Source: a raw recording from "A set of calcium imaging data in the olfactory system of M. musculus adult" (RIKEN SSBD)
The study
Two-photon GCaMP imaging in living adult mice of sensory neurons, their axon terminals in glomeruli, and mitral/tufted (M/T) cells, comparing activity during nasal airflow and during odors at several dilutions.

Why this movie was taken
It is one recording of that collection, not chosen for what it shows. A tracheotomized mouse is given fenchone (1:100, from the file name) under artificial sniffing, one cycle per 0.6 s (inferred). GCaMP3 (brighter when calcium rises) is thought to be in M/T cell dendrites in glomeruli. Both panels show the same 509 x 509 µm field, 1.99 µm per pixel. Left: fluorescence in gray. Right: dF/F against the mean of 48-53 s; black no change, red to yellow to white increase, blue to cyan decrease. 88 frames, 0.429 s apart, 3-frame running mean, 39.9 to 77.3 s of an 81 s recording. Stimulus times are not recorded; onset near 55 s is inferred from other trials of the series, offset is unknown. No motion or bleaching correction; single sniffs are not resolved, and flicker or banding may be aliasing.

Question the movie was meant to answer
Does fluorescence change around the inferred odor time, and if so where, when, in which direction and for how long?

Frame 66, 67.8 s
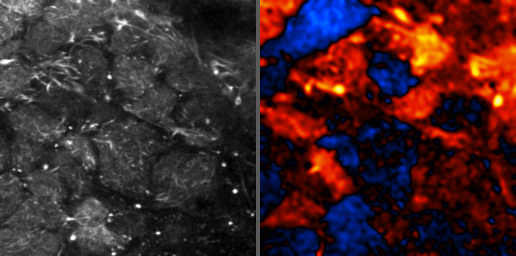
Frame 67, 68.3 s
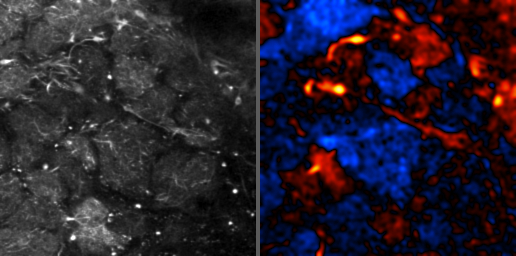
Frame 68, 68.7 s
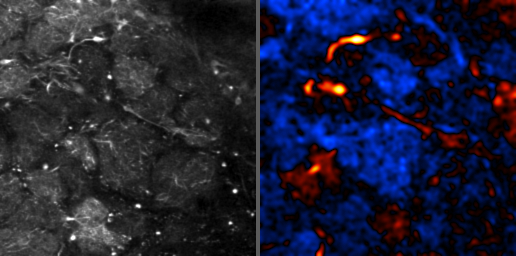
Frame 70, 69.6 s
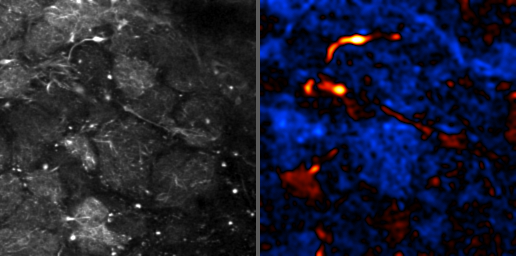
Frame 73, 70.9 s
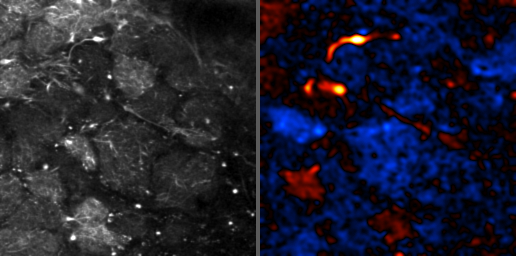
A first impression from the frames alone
A single cell switches on at odor offset and stays on for at least 9 s. Seen: the cell is inconspicuous before and during the response. It rises from 67.8 s as the tufts collapse, about doubles its reference signal by 68.7-69.6 s, and is still bright at 77.3 s, while its neurite slowly dims. The nearby glomerulus is still suppressed at 67.8 s, recovers within about 2 s, and then the cell stays on without it. So the cell's activity does not simply mirror that glomerulus, and it does not hold it down afterwards. Established: GCaMP3 decays in about a second or less, and offset responses occur in a few percent of juxtaglomerular responders [PMC3578271]. Notes record the same dim start and timing in two other fenchone trials. Inference: a plateau this long suggests persistent firing or a calcium plateau after release from inhibition, and not one rebound burst.

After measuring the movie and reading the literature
One bulb cell lights after odor, stays on
In three of three fenchone trials, the same small neuron in one mouse's olfactory bulb stays dim for most of the odor, begins to brighten in its last seconds, lights up strongly as its neighbors fall silent, and is still bright about nine seconds later when the movie ends.

The causal tests are missing: odor duration was never varied, there is no air-only trial, and neither spikes nor inhibition were measured. What is shown is one cell, in one mouse, in three of three trials of one odor.

While fenchone drives most of this field, a small neuron on the edge of a dim glomerulus shows almost nothing. As the odor-driven dendrites fall silent it lights up, with a long curved neurite, and is still bright when the movie ends. Its half-rise comes at 68.1-68.2 s in each trial; odor-driven structures reach half-fall at 67.8-68.5 s. Movement is at most 0.4 pixel and fixed spots keep their intensity. A three-frame running mean cannot produce a nine-second tail.

The first description needs two changes. The rise is about five-fold after ring subtraction, not two-fold. And it does not wait strictly for offset. My first template fit was circular for mid-odor. Refitted, the soma weight is near zero in mid-odor, then reaches 6-9%, 14-18% and 13-21% of plateau by 65.7-67.0 s. The late-odor difference image carries the cell's own shape in three of three trials. By raw threshold it is visible in two of three. Whatever keeps the cell quiet may weaken before the odor ends (inference).

Persistence is real in calcium. At 77.3 s the unclipped soma rim keeps 74-85% of peak and the neurite 41-51%. It is a slow decline: the rim passes 90% at 71.7, 73.9 and 76.0 s. Other structures mostly clear in about one to three seconds, but those are dendrites. Slow somatic clearance after one burst fits almost as well as persistent firing.

Release from inhibition is plausible, not shown: any dip during odor is weak and inconsistent. The suppressed neighbor recovers 0.7-1.3 s after the cell's half-rise, so its recovery is not the trigger, and the active cell does not keep it suppressed. Other elements also leave tails, so I do not claim the cell is unique.

The nearest paper opened, PMC13066794, reports persistent OFF patterns in M/T glomerular dendrites of awake mice. PMC3578271 reports transient OFF cells, 3% of responding juxtaglomerular neurons. PMC4219419 found none in almost 1000 external tufted cell-odor pairs. What remains new is one resolved cell with a foot before offset and deeper neurite decay: a new case of a known kind. The source paper was not readable. Varied odor duration, longer recording and a targeted electrode would decide.

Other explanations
1. Brief rebound burst plus slow somatic calcium clearance, without persistent firing (about 40%; overlaps with the OFF-response reading). For: neurite falls to 41-51% while rim keeps 74-85%; rim declines from 71.7-76.0 s onward. Against: dendrites clear in about 1-3 s, but they are not somata. Not decidable here.
2. Response locked to trial time, or slow late excitation, not to offset (about 12%). For: foot precedes the steep rise in 3 of 3; duration never varies. Against: steep rise coincides with the fall of odor-driven structures in 3 of 3.
3. Response to an airflow or valve change at offset (about 10%). For: no stimulus trace. Against: foot begins before the fall. Not testable.
4. Glial or unhealthy cell (about 5%). Against: thin curved neurite, dim at rest, repeatable rise; no marker.
5. Movement or focus change (<3%). Against: shift <=0.4 px, stable spots, soma and neurite with different time courses.
6. Loss of haze, display scaling or averaging (<2%). Against: raw gray rises 3-fold, ring-subtracted about 5-fold; running mean is only 3 frames.

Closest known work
Nearest: PMC13066794 (opened in passages): Thy1-GCaMP6f M/T dendrites, awake mice, 5 s odors; distinct, anticorrelated OFF ensembles, patterns lasting several seconds, odor identity decodable for up to a minute with repeated odors; release from inhibition proposed. Same: long OFF activity in M/T-labelled glomerular layer. Differs: pooled glomerular units. Left as new: one resolved soma with neurite, its foot before offset, and the deeper decay of the neurite.
PMC3578271 (opened in passages): 3% of responding juxtaglomerular cells OFF; durations varied to prove offset locking; 4 of 7 inhibited cells rebounded. Same: single juxtaglomerular OFF cell. Differs: described as transient, short pulses (typically 2 s).
PMC4219419 (opened in passages): occasional OFF in MCs, rare in glomerular interneurons, none in almost 1000 eTC-odor pairs. Differs: makes an ordinary external tufted cell less expected here.
PMC6620393 (opened in passages): rat-slice vasopressin superficial tufted cells mostly inhibited by nerve stimulation, small rebound. Differs: slice, no sustained OFF.
PMC6597857 (opened in passages): superficial tufted and periglomerular dynamics under artificial inhalation; nothing on sustained offset in the passages read.
PMC3610170 (opened in passages): sniff bursts at odor offset in awake mice can mimic offset responses. Differs: tracheotomized mouse with inferred artificial sniffing.
PMC13379368 (opened in passages): periglomerular imaging, 3 s post-odor window.
PMC3761593 (tried, not in collection): recalled odor-afterimage paper, unverified.

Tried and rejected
Movement, focus, copied trials: rejected. Haze unmasking: rejected by ring subtraction. Soma-core decay constants (34-63 s): dropped, 18-19 pixels clip; rim used. My template fit in a check: its mid-odor zero was circular, replaced by a check. My earlier statement that the soma hardly falls for several seconds after peak: withdrawn, the rim loses 10% by 71.7 s in the main movie. 'Pure switch at offset': rejected, foot in 3 of 3, though raw threshold shows it in 2 of 3. Odor-time rise in the raw soma ROI (about 1.4x): read as neighboring neuropil, since soma weight is near 0. Dip below baseline: only weak and inconsistent. Uniqueness: not claimed. A soft element at (74,88) stays raised but is active during odor and keeps 28-43%; a small spot near the cell at (135,36) keeps 50-84%, also odor-active; tiny edge components keep 78-121%. 'PMC3578271 supports long offset responses': it reports transient ones. One search refused at the limit.

